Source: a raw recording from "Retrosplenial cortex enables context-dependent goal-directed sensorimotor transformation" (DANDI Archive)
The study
Thirsty head-fixed mice learn to lick for water within 1 s of a 3 ms deflection of one whisker, but only during one of two background noises, which alternate every 20 trials. Licking after a 10 ms tone is always rewarded. The authors ask how context changes cortical activity flow from sensation to movement.

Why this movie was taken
One of many sessions imaging left dorsal cortex through the cleared skull; not chosen for its content. Widefield GCaMP6f in layer 2/3 excitatory neurons (line inferred): brighter means more population calcium; single cells unresolved. One dF/F panel, each pixel's 25th percentile subtracted, -1.9% (black) to +4.0% (white). Anterior right, lateral up, midline at bottom, though the view may be rotated or mirrored. The caption places non-brain, flickering with movement, at top right. Pixels 27.8 µm. 200 frames, 0-29.85 s, each averaging 15 raw 100 Hz frames (0.15 s), smoothed. No haemodynamic, motion or bleaching correction here. Brown noise (whisker rewarded). Whisker deflection 2.9 s, first lick ~4.1 s, water; tone 28.2 s, first lick ~29.0 s, water. Other movements unlisted. Approximate atlas positions (x from left, y from top, %): whisker S1 (36,42), whisker S2 (34,26), auditory (26,18), tongue/jaw S1 (61,41), tongue/jaw M1 (74,52), anterolateral motor (80,66), whisker M1/M2 (70,81), retrosplenial (43,90).

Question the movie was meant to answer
Does dorsal cortical brightness change around the whisker deflection, tone and licks, or at other times, and if so where and when?

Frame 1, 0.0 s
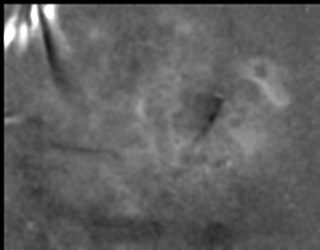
Excitatory neurons in layer 2/3 of the left dorsal cortex carry GCaMP6f, so each patch of brightness reports the pooled calcium of many neurons, their spiking and their neuropil, rather than single cells. Whisker deflection normally reaches whisker S1 and S2 through brainstem and thalamus, and these areas project to whisker motor cortex. Licking engages tongue/jaw sensory and motor cortex, with anterolateral motor cortex implicated in planning licks in other studies. The experiment asks how brown noise, which makes the whisker cue worth a lick, shapes that flow; the tone offers a comparison that is rewarded in either context.

Before any listed stimulus, the cortex is near its low reference level, with no strong focus in whisker S1 or S2. The tissue around tongue/jaw M1 is slightly brighter, while a patch near tongue/jaw S1 and the retrosplenial strip near the midline are dimmer; these modest differences could be ongoing activity, but one frame cannot say. The thin dark lines and the sharp-edged dark wedge probably follow vessels, where blood volume and small movements alter the light. The saturated streaks in the posterior-lateral corner are too narrow and sharp for a population response, and probably reflect motion at vessels or tissue edges.

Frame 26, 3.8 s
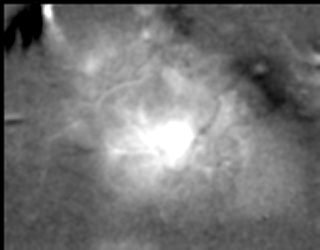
By 3.8 s, about 0.9 s after the whisker deflection and 0.3 s before the first listed lick, neurons in somatosensory cortex medial and anterior to whisker S1 are strongly active. Their signal saturates the scale, with a broad, weaker rise reaching toward the frontal motor areas. This site lies medial and posterior to the tongue/jaw S1 point, so it is probably limb cortex, driven by a body or paw movement starting before the lick; premovement motor drive is also possible.

Whisker S1 and S2 step up by almost 1% at 3.0 s, the first moment after the deflection, which fits a sensory response. The brighter patch between whisker and tongue/jaw S1 at 3.1-3.3 s began rising by 2.7 s, so it is not simply evoked. A similar rise swept whisker S2 and S1 at 0.8-1.2 s without a listed stimulus, so one step is not proof.

Movement probably starts at 3.6 s, when the posterior-lateral streaks and a frontal-lateral patch flip dark and the limb-like rise begins. In a GFP-only mouse doing the same task, movement brightens this cortex by only about 1%, without a focus, so the more than 3% rise here is mostly calcium.

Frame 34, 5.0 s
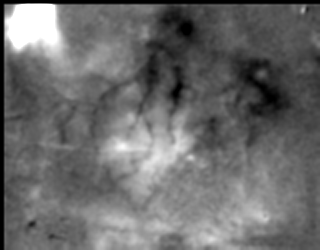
Licking now recruits the orofacial cortex: by 4.2 s, right around the first lick (~4.1 s), tongue/jaw S1 lights up to saturation and merges with the limb-like focus already active beforehand. Frontal cortex from tongue/jaw M1 to the anterolateral motor area also strengthens, more weakly and diffusely. Tongue and jaw touch, water contact and motor drive probably all contribute; 0.15 s averaging cannot separate command from feedback. In a GFP-only mouse, movement brightens these areas by less than about 1%, so most of the 2.5-3% rise here is calcium. The earlier onset of the medial focus supports a body or paw movement preceding the lick.

The response wanes from 4.5 s, and by 5.0 s tongue/jaw S1 has lost its focus while the limb-like area keeps a weaker glow. Some of that fall may be optical: branching vessels darken from 4.8 to 5.0 s, as expected when active cortex draws in blood that absorbs light. The posterior-lateral wedge flips to bright at the same time, so movement contributes too. Patchy brightening near retrosplenial and medial frontal cortex is better explained by movement or blood, because the GFP mouse shows midline brightening of similar size during movement.

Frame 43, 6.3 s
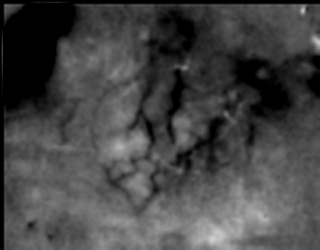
Neurons in the limb-like somatosensory cortex fire a second wave: the focus regains strength by 5.4 s and peaks near saturation at 5.7 s. Its anterior part then drops by 5.8 s, while its posterior part holds on longer and is weak by 6.3 s. Tongue/jaw S1 does not regain its focus, so a renewed body or paw movement, perhaps while the mouse consumes water, is more likely than orofacial drive alone.

Blood vessels probably dilate behind this activity. Thick branches just posterior and lateral to tongue/jaw S1, and a network between tongue/jaw S1 and M1, darken progressively one to two seconds after the first lick, as does a loop around the limb-like focus. A GFP-only mouse darkens between tongue/jaw S1 and M1 about 1.5 s after its licks, so this needs no fall in calcium; the added absorption may hide remaining signal.

The midline strip and medial frontal cortex stay bright through 5.0-6.0 s, as they do during movement in the GFP mouse. A patch between auditory cortex and whisker S2 brightens around 5.8 s without a listed tone. Self-generated sound or touch could drive it, but the neighbouring wedge, which abruptly turns black at 6.2 s, makes movement a serious alternative.

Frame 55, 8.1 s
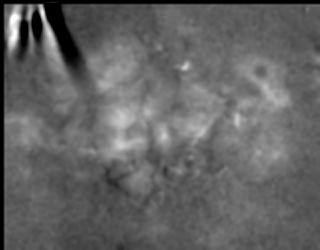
Neurons around whisker S1 and S2 become active again by 8.1 s without a listed stimulus, as one focus at the medial edge of whisker S1, a smaller one toward limb-like cortex and a broader patch over S2; self-generated whisking or other face movement is a plausible driver. Just before this, from 7.5 s, cortex slightly medial to tongue/jaw S1 regains a focus, perhaps from renewed licking or forepaw movement, and it fades to a diffuse glow by 8.1 s. Earlier, the posterior limb-like patch glows once more at 6.8 s between dark vessels, a weak echo of the 5.7 s wave. Anterolateral motor cortex shows only a weak late rise.

The vessel network is darkest around 6.5-6.9 s and then clears, leaving remnants posteriorly and medially. That fits blood volume relaxing after the lick-related activity, although its speed suggests that movement helps.

The movement bout probably ends around 7.5 s: the frontal-lateral patch, dark since 3.6 s, returns to bright by 7.8 s, and medial frontal brightening falls by about half. The medial signal was strong under both bright and dark wedge, so the wedge alone does not explain it, but its course follows the bout as a whole. The 8.1 s foci come after the patch has settled, which favours neuronal activity.

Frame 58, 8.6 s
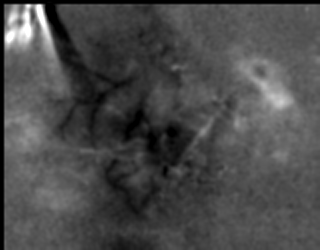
The activity around whisker S1 and S2 ends within about half a second, and blood probably fills the vessels feeding that cortex. The two foci and the S2 patch shrink through 8.2 s and are nearly gone by 8.4 s. A branching vessel tree then sharpens across whisker S1 and toward S2, and by 8.6 s the tissue between its branches is also below reference.

Darkening starts earlier, by 8.2 s, between the limb-like area and tongue/jaw S1, which was active at 7.5 s. That order fits neurovascular coupling, with each region's blood rising after its own activity, and supports the 8.1 s foci being neuronal. The steep drop from 8.4 to 8.6 s is fast for dilation alone, but the posterior-lateral streaks hardly change then, so movement is a weaker explanation. Absorption may hide residual calcium.

The anterolateral motor glow fades, while the frontal-lateral patch around its fixed dark spot stays as bright as it has been since 7.8 s, so the preparation is probably lying still in its resting position. A faint posterior-medial patch, possibly visual cortex, appears at 8.6 s.

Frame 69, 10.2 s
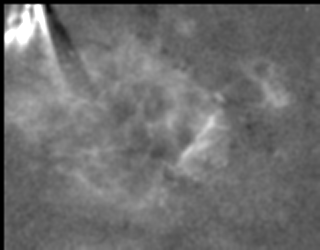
Blood volume probably surges through the whisker S1 and S2 territory, hiding whatever calcium remains. The vessel tree seen at 8.6 s gives way by 8.9 s to a broad dark area that passes the bottom of the scale over both fields and reaches toward auditory cortex. It extends posteriorly by 9.2 s, lifts from 9.5 s, and is mostly gone by 9.9 s, lasting longest near whisker S1 and in limb-like cortex. Vessel-shaped darkening followed by the tissue between, within a second of the 8.1 s activity, fits neurovascular coupling, although in mouse whisker cortex the order in which vessel compartments respond varies widely [PMC8270975], so the sequence is not diagnostic. A GFP-only mouse also shows vessel-centred dark patches arising without a listed stimulus, so no neuronal silence is required. The posterior-lateral streaks stay bright throughout, so movement is a weaker explanation.

By 10.2 s the surrounding somatosensory cortex is slightly above reference, perhaps from blood clearing as much as from firing. Weak brightening between S1 and retrosplenial cortex peaks around 9.3-9.6 s and may be parietal or visual activity. The frontal-lateral patch dims only slowly and keeps its shape to 10.2 s, consistent with tissue at rest rather than a burst of activity.

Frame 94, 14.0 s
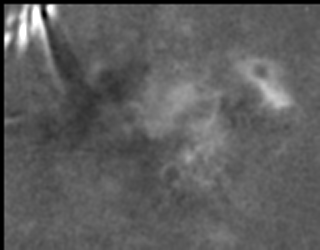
Somatosensory neurons fire in two bouts without a listed stimulus, each with a brief movement. At 10.3-10.5 s the wedge turns black and the frontal-lateral patch dims while a focus appears between limb-like and tongue/jaw S1 cortex, reaching about 3.6%. That is more than movement gives in a GFP-only mouse away from midline vessels, so it is probably partly calcium, driven by paw or face movement.

A compact focus at the posterior border of whisker S1 and S2 accompanies this and outlasts it to 11.0 s, at the tip of the black wedge. It reappears at 11.9 s and nearly saturates at 12.0 s, probably from whisking or face touch. The frontal-lateral patch is black at 11.7-11.9 s, so this bout too begins with movement; the patch has mostly recovered when the focus peaks, which favours real activity. Limb-like, tongue/jaw and frontal cortex share a plateau near 2% until 12.6 s, suggesting a broader movement or arousal event.

The sharp focus shrinks after 12.2 s, but posterior whisker cortex flickers on to 13.2 s. The limb-like area darkens by 12.9-13.3 s, then whisker territory by 14.0 s, probably as blood volume rises, though movement could add to it. Tongue/jaw S1 glows weakly at 14.0 s.

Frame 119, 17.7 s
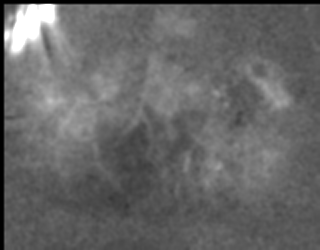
Orofacial neurons give the strongest response of this interval without a listed stimulus. At 17.2 s the posterior side of tongue/jaw S1 brightens, and by 17.4 s it reaches about 3% while anterolateral motor cortex rises to nearly 2%. The frontal-lateral patch inverts only at 17.4 s, so the focus leads the visible displacement. This resembles the lick pattern and could be an unlisted lick or jaw movement; it fades to a glow by 17.7 s.

Earlier, weaker activity precedes it. Posterior tongue/jaw S1 strengthens with a small medial companion at 14.3-14.6 s, and limb-like cortex darkens from 14.7 s. At 15.9 s a focus lights just anterior to whisker S1; by 16.1 s, as the wedge and frontal-lateral patch turn black, the brightest focus instead lies in limb-like cortex, persisting at 16.2 s after the wedge has recovered. A whole-body movement with whisking would link them, while displacement may add to the diffuse medial and parietal brightening.

Darkening begins over whisker territory by 16.5 s and deepens across S1 and S2 by 17.1 s, about a second after activity, as expected of blood volume. By 17.7 s it has shrunk to medial S1, and the weaker glows over S2 and posterior to S1 may be new activity or clearing blood.

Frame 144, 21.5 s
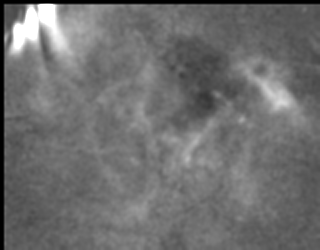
Neurons posterior to whisker S1, then around it, probably become active without a listed stimulus. Darkening over S2 and the cortex between whisker and tongue/jaw S1 first replaces the 17.4-17.7 s glow, deepest at 18.0 s, about half a second after that activity, as expected of local blood. By 18.9 s two foci strengthen posterior to whisker S1, perhaps in lateral visual or posterior whisker cortex. By 19.5 s they fade and a weaker focus spans anterior whisker S1 toward tongue/jaw S1. The frontal-lateral patch stays bright through this time, favouring neuronal activity; whether it spreads or arises separately is unclear.

From 19.8 to 20.4 s a movement inverts the frontal-lateral patch to black. A diffuse glow over tongue/jaw S1 and limb-like cortex rises with it to nearly 2% and fades as the patch recovers, so displacement may account for much of it. Whisker S1 is darkest around 20.7 s; by 21.2 s it recovers while tongue/jaw S1 and the cortex lateral to it darken until 21.5 s. This shift follows the order of the preceding brightening, as expected of local blood supply, though movement remains possible.

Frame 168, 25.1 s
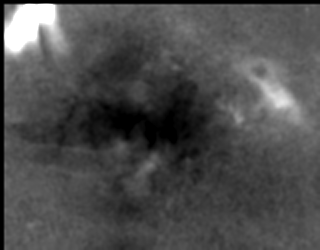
The mouse probably makes a larger movement from 22.8 to 23.4 s, and somatosensory neurons fire around it without a listed stimulus. A weak patch between whisker and tongue/jaw S1 appears at 22.1 s and fades by 22.6 s. At 22.8 s the wedge turns black, with the frontal-lateral patch following by 23.0 s. Whisker S1 brightens briefly at movement onset along sharpened vessel edges, so that and the diffuse glow of 23.0-23.3 s could be largely movement. A clear focus over limb-like cortex emerges at 23.4 s and persists to 23.9 s, after both structures have flipped back to bright, extending posteromedially; this favours real activity, perhaps paw or body feedback. By 24.4 s activity has weakened to smaller foci medial to whisker S1 and over S2, the latter perhaps whisker- or face-related.

Blood volume then probably surges. Frontal motor cortex and anterior limb-like cortex darken by 24.4 s; by 25.1 s whisker S1 and the cortex toward tongue/jaw S1 reach the bottom of the scale, with weaker darkening posteriorly. The frontal-lateral patch stays steadily bright meanwhile, so movement is a weaker explanation. A surviving glow medially may be lingering calcium.

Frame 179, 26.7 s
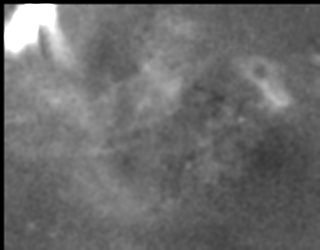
Blood probably drains from the somatosensory territory, lifting the absorption that had hidden neuronal signal. The dark zone over whisker S1 first extends posteriorly by 25.4 s, then retreats toward medial S1 and limb-like cortex by 25.8 s, and is largely gone by 26.4 s. It lasts nearly two seconds, and the frontal-lateral patch, which inverts in each larger movement, dims only gradually meanwhile, arguing against displacement. The medial glow that might have been lingering calcium fades by 25.6 s.

As the darkness lifts, neurons may fire again without a listed stimulus. By 26.1 s, cortex between tongue/jaw S1 and M1 brightens along with a band between S1 and retrosplenial cortex, perhaps parietal or medial visual; both weaken by 26.7 s. Both lie largely outside the darkest zone, favouring activity, but similar brightening as blood cleared near 9.6 s means a blood undershoot may contribute.

By 26.7 s a modest glow remains anterior to whisker S1, while cortex near anterolateral motor cortex darkens, perhaps with local blood filling. The pre-tone baseline is therefore not quiet.

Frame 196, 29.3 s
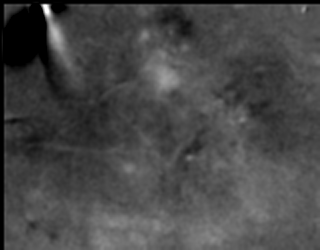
Tone onset at 28.2 s is followed by a movement and then by orofacial activity just ahead of the first lick (~29.0 s). By 28.4 s the wedge loses its brightness, the frontal-lateral patch vanishes and vessel edges sharpen. A glow from whisker S1 into limb-like cortex peaks at 28.5 s near 2%, centred on limb-like cortex; it mixes movement with possible activity and is gone by 28.8 s. It is far weaker than the limb-like focus before the whisker-trial lick. No distinct focus appears at auditory cortex, though the disturbed tissue beside it could mask a brief response.

From 28.7 s neurons lateral and posterior to the tongue/jaw S1 point form a clear focus, strongest at 28.8-29.1 s with weaker signal reaching that point, probably as the jaw or lips move before the detected lick. It weakens by 29.3 s.

Whisker S1, already active without a listed stimulus at 27.2-27.6 s, darkens by 29.3 s, as delayed blood filling would predict. Retrosplenial and medial frontal cortex brighten slightly, as the midline does during movement in a GFP-only mouse, so movement remains the likeliest source.

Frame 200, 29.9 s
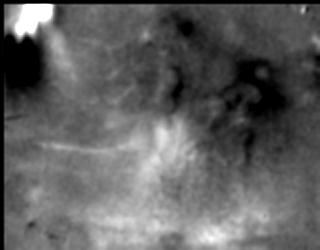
After the tone-trial lick, activity shifts from orofacial to limb-like somatosensory cortex. The focus posterior and lateral to tongue/jaw S1 fades, while a diffuse glow medial and anterior to whisker S1 grows from 29.4 s and becomes a strong limb-like focus by 29.9 s. Paw or body movement during drinking probably drives it. Here the strong focus follows the lick, with only a weak glow before it, whereas in the whisker trial it was already saturated before the lick.

Blood probably fills vessels serving the licking cortex. Branching darkness deepens steadily from 29.4 s beside the fading orofacial focus and across lateral frontal cortex, resembling the whisker-trial network, and may hide motor calcium. Whisker S1's darkness meanwhile lifts.

The wedge flips to bright, then partly black, so movement contributes. Medial frontal and retrosplenial brightening grows through both states, as it did around the first lick. A GFP-only mouse shows the same combination during movement, with a bright midline and dark posterior-lateral and frontal-lateral edges, so this pattern is not evidence of medial activity. Lick-related changes thus recur in both trials, amid substantial unprompted activity.

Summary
Layer 2/3 excitatory neurons report population calcium through GCaMP6f, while blood and movement also alter the light. In other work, a whisker stimulus focally activates primary and secondary whisker somatosensory cortex [PMC8285666]. Here, whisker S1 and S2 stepped up by almost 1% at 3.0 s, after the 2.9 s deflection. Movement probably began at 3.6 s, and limb-like somatosensory cortex was strongly active by 3.8 s, before the first lick (~4.1 s). Tongue/jaw S1 joined at 4.2 s, with weaker frontal signal, and the limb-like focus peaked again at 5.7 s, probably through paw or body movement.

Without listed stimuli, whisker territory lit up at 8.1, 12.0 and 15.9 s, tongue/jaw S1 at 17.4 s, and limb-like cortex or its anterior border at 10.5, 16.1 and 23.4-23.9 s. Brief movements accompanied several of these. Darkening often followed within about one to two seconds, notably at 8.6-9.9 and 24.4-26.4 s, probably from rising blood volume. After the 28.2 s tone, orofacial cortex was active by 28.8 s, just before the lick (~29.0 s), and limb-like cortex strongly by 29.9 s. Vessels darkened after both licks.

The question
Partly. Brightness changes most clearly around the licks: limb-like cortex at 3.8 s, tongue/jaw S1 at 4.2 s, limb-like cortex again at 5.4-5.7 s, then orofacial cortex at 28.8 s and limb-like cortex at 29.9 s. These early foci exceed the roughly 1% that movement produces there in a GFP-only mouse, so they are mostly calcium; midline brightening does not exceed that control. The whisker response at 3.0 s is plausible, but a similar patch arose unprompted at 0.8-1.2 s, and the patch anterior to it began before the deflection. No distinct auditory focus follows the tone, though disturbed tissue could mask one. Strong unprompted changes fill the interval. One trial of each type, uncorrected blood and motion, and unlisted movements prevent firm attribution. With brown noise only, the movie cannot show a context effect, nor separate motor command from sensory feedback.

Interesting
1. Blood may follow local activity: after the 8.1 s whisker-area activity, vessels darkened first (8.6 s), then the whole territory (8.9 s). This could be neurovascular coupling that hides calcium. Moderately sure: a GFP-only mouse also shows vessel-centred darkening, including about 1.5 s after licks. Test with interleaved violet or green reflectance imaging.

2. Limb-like activity saturated before the whisker-trial lick but became strong only after the tone-trial lick, with a weak glow before it. Paw or body movement may be timed separately from licking. In another session of this mouse a limb-like focus also preceded a whisker-trial lick and was absent when the mouse did not lick. Low confidence with so few trials; test with paw and jaw video, limb mapping and many trials.

3. Cortex looks similar after both licks (6.3 and 29.9 s): medial frontal cortex brightens while a frontal-lateral patch, bright at 0.0, 14.0 and 25.1 s, turns black. A GFP-only mouse shows the same pattern during movement, so displacement or blood is likely for both; that patch also inverted in brief movements at 11.8, 16.1, 17.4, 20.1 and 23.1 s. Test with image registration and reflectance imaging in this mouse.

